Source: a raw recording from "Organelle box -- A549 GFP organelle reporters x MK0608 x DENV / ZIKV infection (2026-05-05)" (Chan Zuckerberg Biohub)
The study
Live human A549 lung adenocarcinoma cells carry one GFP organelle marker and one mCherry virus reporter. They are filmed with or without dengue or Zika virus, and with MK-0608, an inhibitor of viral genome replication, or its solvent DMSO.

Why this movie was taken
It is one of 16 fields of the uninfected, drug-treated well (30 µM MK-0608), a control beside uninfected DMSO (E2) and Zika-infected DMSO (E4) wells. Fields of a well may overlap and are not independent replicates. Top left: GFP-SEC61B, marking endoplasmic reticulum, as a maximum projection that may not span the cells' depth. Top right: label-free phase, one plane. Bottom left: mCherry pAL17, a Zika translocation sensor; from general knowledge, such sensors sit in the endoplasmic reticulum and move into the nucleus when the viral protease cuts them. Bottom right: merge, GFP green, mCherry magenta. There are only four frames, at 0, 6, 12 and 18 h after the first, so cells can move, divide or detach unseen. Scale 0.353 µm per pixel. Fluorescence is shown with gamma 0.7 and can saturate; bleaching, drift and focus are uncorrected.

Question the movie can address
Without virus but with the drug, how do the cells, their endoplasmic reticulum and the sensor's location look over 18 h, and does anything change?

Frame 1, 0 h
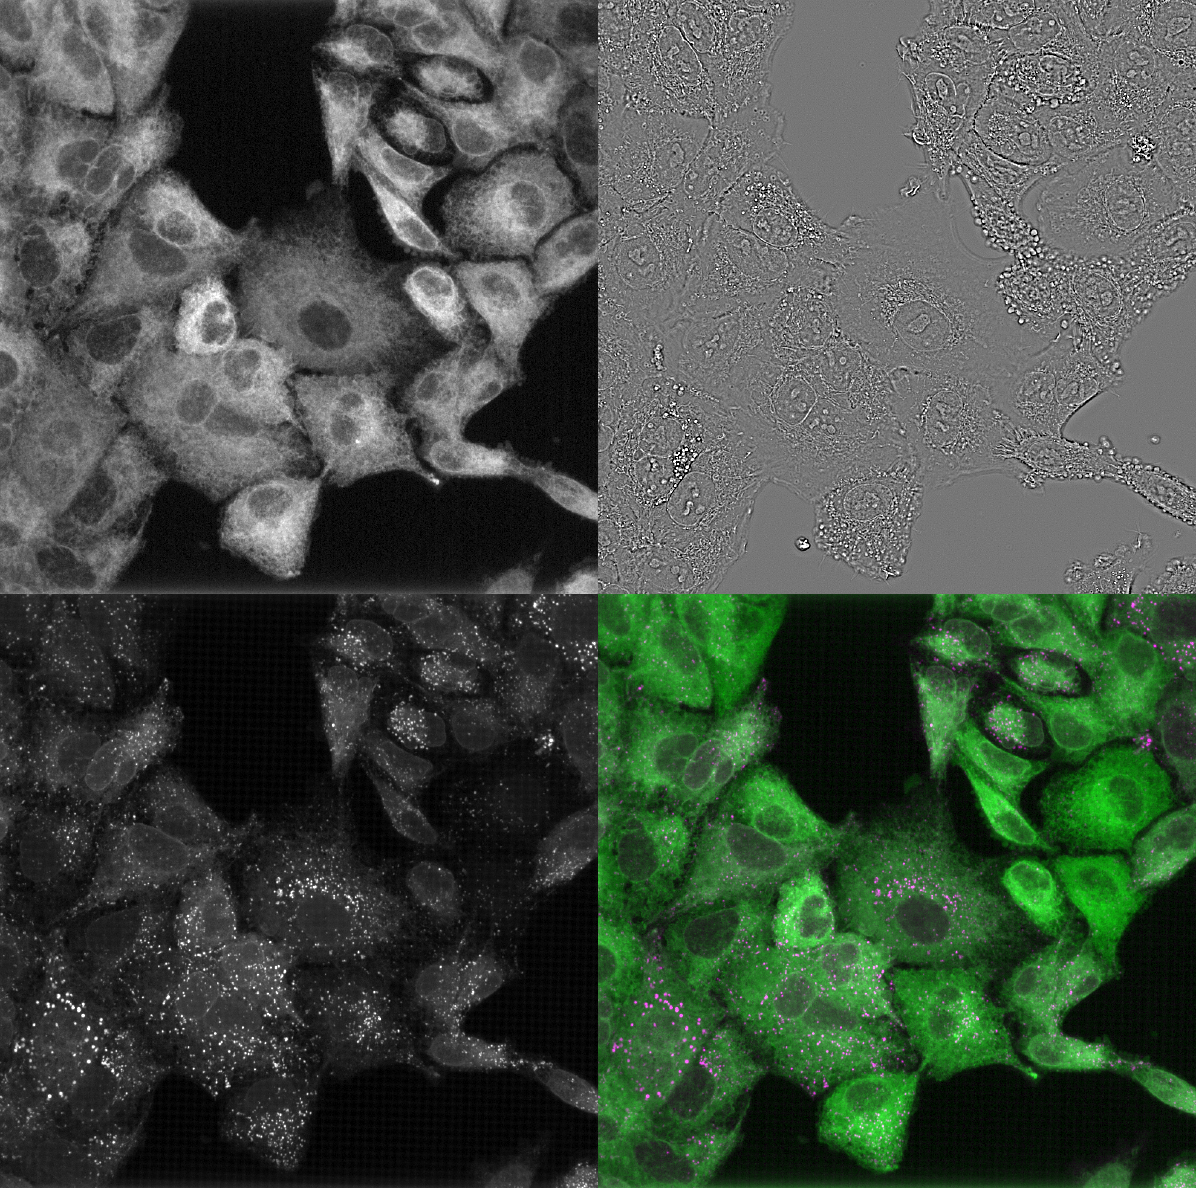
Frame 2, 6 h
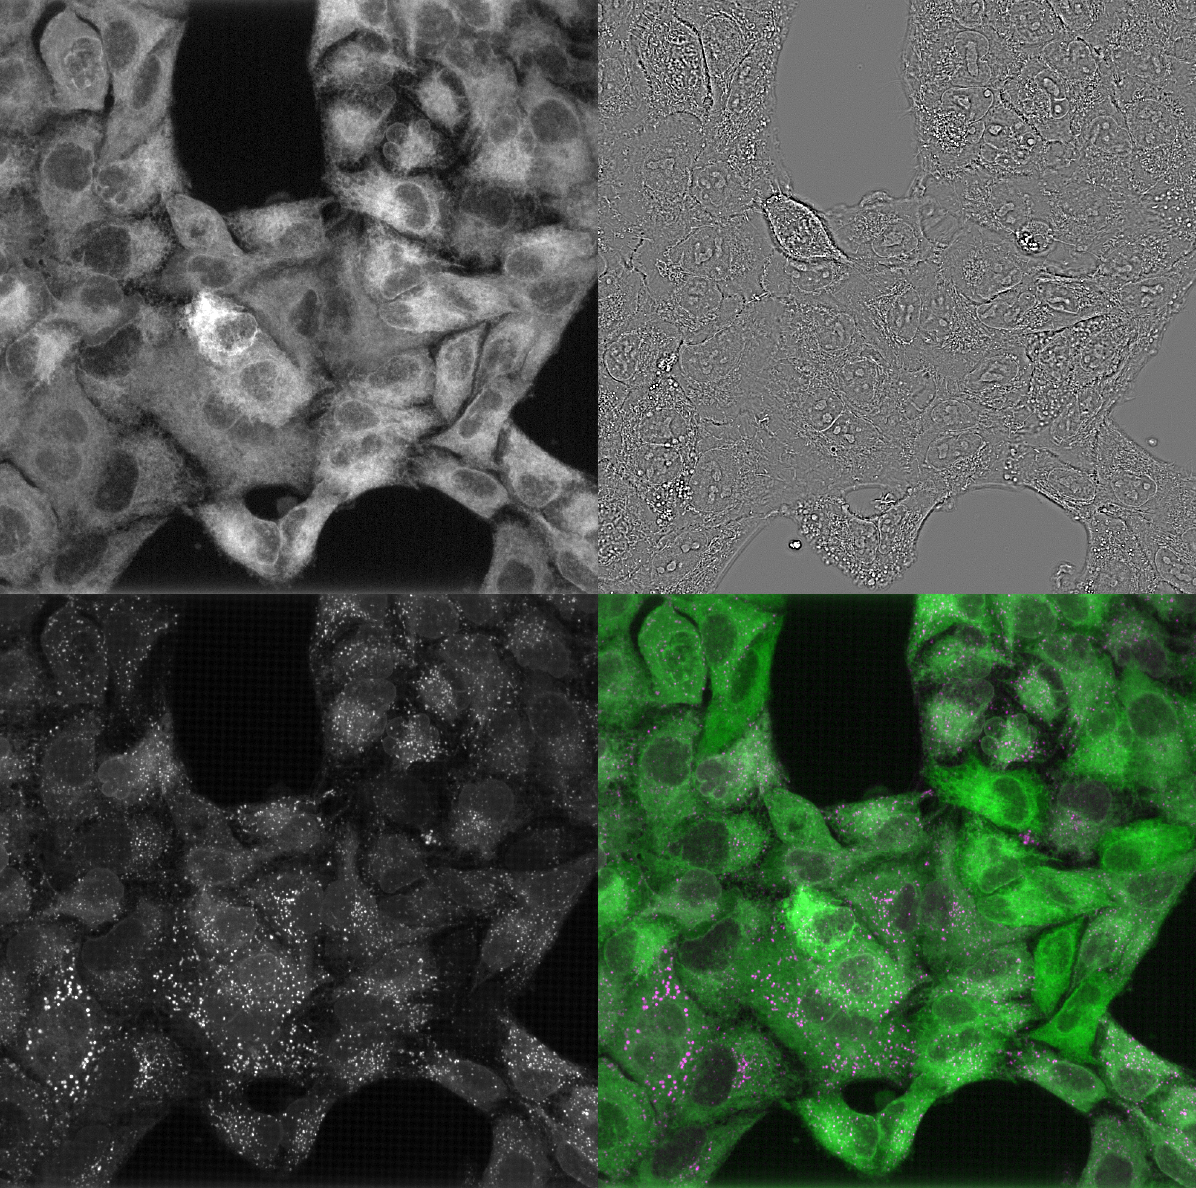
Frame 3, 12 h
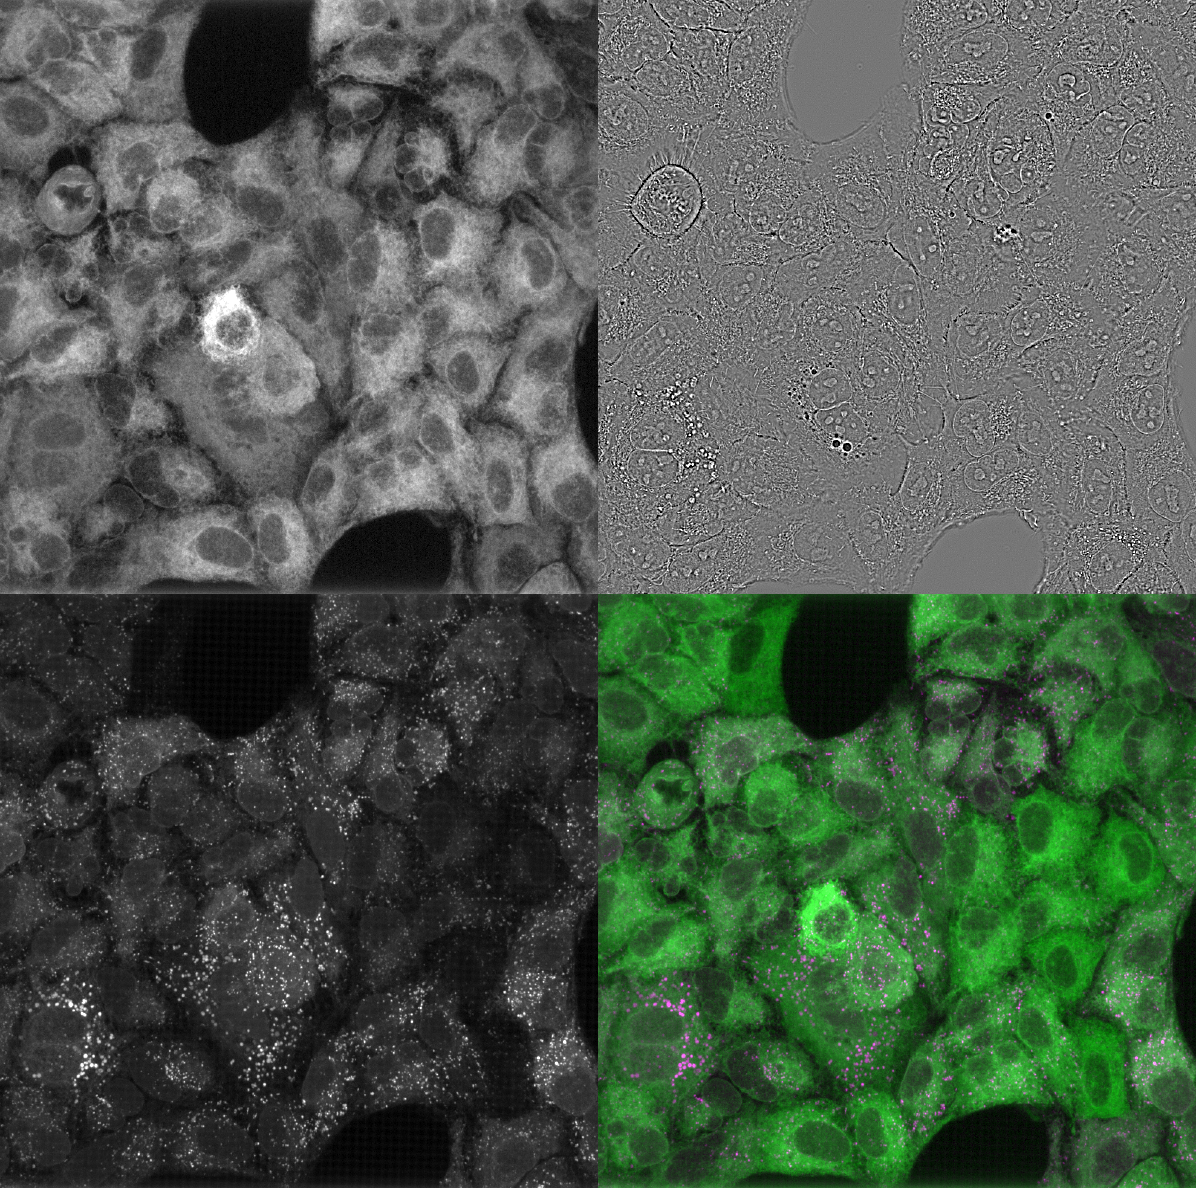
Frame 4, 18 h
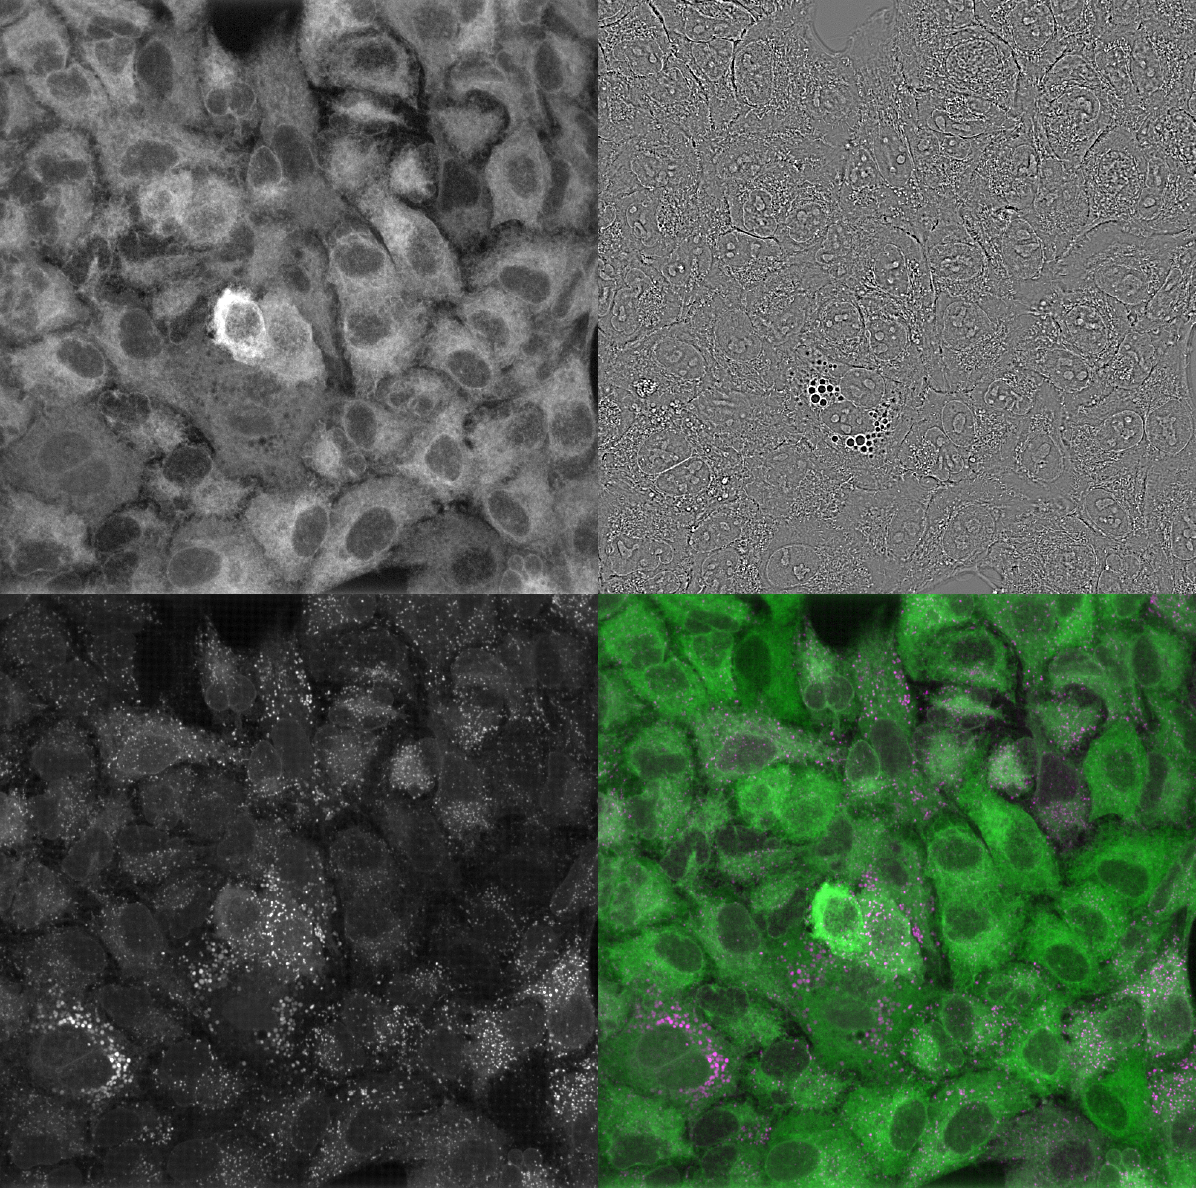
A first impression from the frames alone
One binucleate cell fills with large droplets that seem to displace its ER, while its neighbours do not. Seen: this cell was binucleate from the start. It holds one small phase-dark droplet at 6 h, several at 12 h and more than twenty at 18 h, the largest about 3 µm. SEC61B is lower at droplets than around them, so ER membrane seems excluded. No other cell in the field shows a comparable build-up. Known: lipid droplets bud from the ER and lack SEC61B in their core; vacuoles would exclude it too. Inference: steady growth in number and size suggests a progressive metabolic or vacuolar change in one large cell that did not visibly divide, not a uniform drug response. Impaired mitochondrial fatty-acid use, lipid uptake, or endolysosomal swelling could each produce it. The notes report a similar droplet-ringed multinucleate cell in another drug field but small dark droplets in DMSO, so a drug contribution is an untested hint.

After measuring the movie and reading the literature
Dark round bodies build up in one cell
In one of the large two-nucleus cells in this field, dark round bodies with less of the endoplasmic reticulum marker inside them appeared by 12 hours and were more numerous at 18 hours; what they are, and whether the drug matters, was not tested.

Against the stronger readings first: nothing here identifies the bodies, and the direct matching test mostly failed. An mCherry peak lay on 17 of 56 bodies, beyond chance in 2 of 5 crescents, and pixelwise phase-mCherry correlation is about zero.

What is seen is one broad, dim-SEC61B cell with two nuclei. Counting round phase-dark bodies large enough not to be texture (at least 1.4 µm), a box around it holds 0, 0, 4 and 16 at 0, 6, 12 and 18 h, against 17 in the whole field at 18 h and 7 at 12 h. The first reader's observation is confirmed, with 'no other cell' slightly too strong at 12 h. SEC61B inside the larger bodies at 18 h (n=16) is below every shifted control; at 12 h this holds for two of the four larger bodies as a class and not for the other two. This is exclusion by each body, as any lipid droplet or vacuole would give, and not wider ER disruption.

Bodies under 1.4 µm have more mCherry on average than any shifted position at 12 and 18 h; larger classes do not. The shifted positions were not confined to mCherry-bearing cytoplasm, and texture is included, so this is suggestive. mCherry persists in lysosomes, and published inhibitor-induced vacuoles show small filled and large empty members. Swollen endolysosomes are my leading reading at about 45%. Against dilution, one 2.6 µm body holds raised mCherry. Separate dark vacuoles among mCherry lysosomes and lipid droplets remain open; the contrast-sign control rests on few points.

Could the processing have made it? Phase is one filtered plane, so halos, contrast inversion or a change of plane could alter number and size. GFP is a maximum projection (mCherry's projection is not stated), which dilutes true holes and can overlay mCherry from other depths. The SEC61B deficits make a pure phase artefact unlikely, but apparent growth could partly be bodies entering the plane; only four frames exist.

Drug and binucleation are untested. A weaker case appears by eye in one of two other drug fields, where large bodies come and go (0, 1, 0, 1). None of three DMSO fields has a body of at least 2 µm, but one has a cluster of small ones. Each arm is one well. A second binucleate cell in the main field does not do it, and binucleate cells were not counted.

Nearest known result: dark-vacuole bodies in COS-7 cells (PMC6987131). What is left as new is a time course in one cell. The record has no paper.

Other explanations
(1) Fluid vacuoles that are not lysosomes ('dark-vacuole bodies' or macropinosomes), crowded among separate mCherry lysosomes; about 25%. For: 1-3 µm, beside nuclei, darker than cytoplasm (PMC6987131); no mCherry enrichment in larger classes; peaks on only 17 of 56 bodies. Against: mean mCherry enrichment in small bodies. (2) Lipid droplets; about 20%. For: round, sharp, exclude SEC61B; large droplets change appearance with focal position (PMC12914761). Against: dark cores, if dark means low index, which is not calibrated here. (3) Mainly a change of imaged plane, or overlying material, giving apparent growth; about 10%. For: one phase plane only, four frames; in E3_13 a large body is present at 6 h and absent at 12 h. Against: in-register SEC61B deficits in a separate channel and repeated increase from 6 to 12 to 18 h. Whole-field sharpness (14.2 to 16.5) does not exclude a local plane shift. (4) A drug cause, whatever the bodies are: cannot be tested with one well per arm.

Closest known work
Nearest: PMC6987131 (passages read): COS-7 dark vacuoles, index below cytosol, mean 1.56 µm, about 43 per plane, arising near the nucleus and fusing to grow; 31-35% share late endosome/lysosome features. Same: size, place, dark contrast. Differs: common and neutral there; here one A549 cell over 18 h, identity unknown. Left as new: only the time course in this cell and the size-dependent mean mCherry, both n=1 cell. PMC10803372 (passages read): inhibitor-induced late endosome/lysosome vacuoles in cancer lines including A549; under 3% of DMSO cells vacuolated; those above 2 µm mostly empty, smaller ones hold content. Different drug and widespread. PMC10669708 (passages read): low-index vacuoles in senescent engulfing cells; much larger. PMC3931630 (passages read): mCherry persists in lysosomes. PMC12914761 (passages read): droplet appearance depends on size and focus. PMC4862633 (passages read): this drug against Zika; returned passages do not mention vacuoles. PMC6199859 (not opened, abstract): giant polynucleate A549 cells.

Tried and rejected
Dark-spot counts without a shape filter: swamped by texture and cell edges. Pixelwise phase-mCherry correlation in the cell: about -0.02 at 12 and 18 h, no support for co-localisation; phase-SEC61B 0.12-0.21 at zero shift, but already 0.11 at 6 h, so not specific to the bodies. mCherry peak matching: 17 of 56, 2 of 5 crescents. Size against mCherry, Spearman -0.33, p=0.03, 45 detections in one cell, texture included: weak. Neighbouring binucleate cell as sign control: 22-33% of mCherry peaks on bright phase versus 15-18% of pixels, but 11-21% lie on dark phase too: weak. Whole-field sharpness as a focus test: does not settle the local plane.

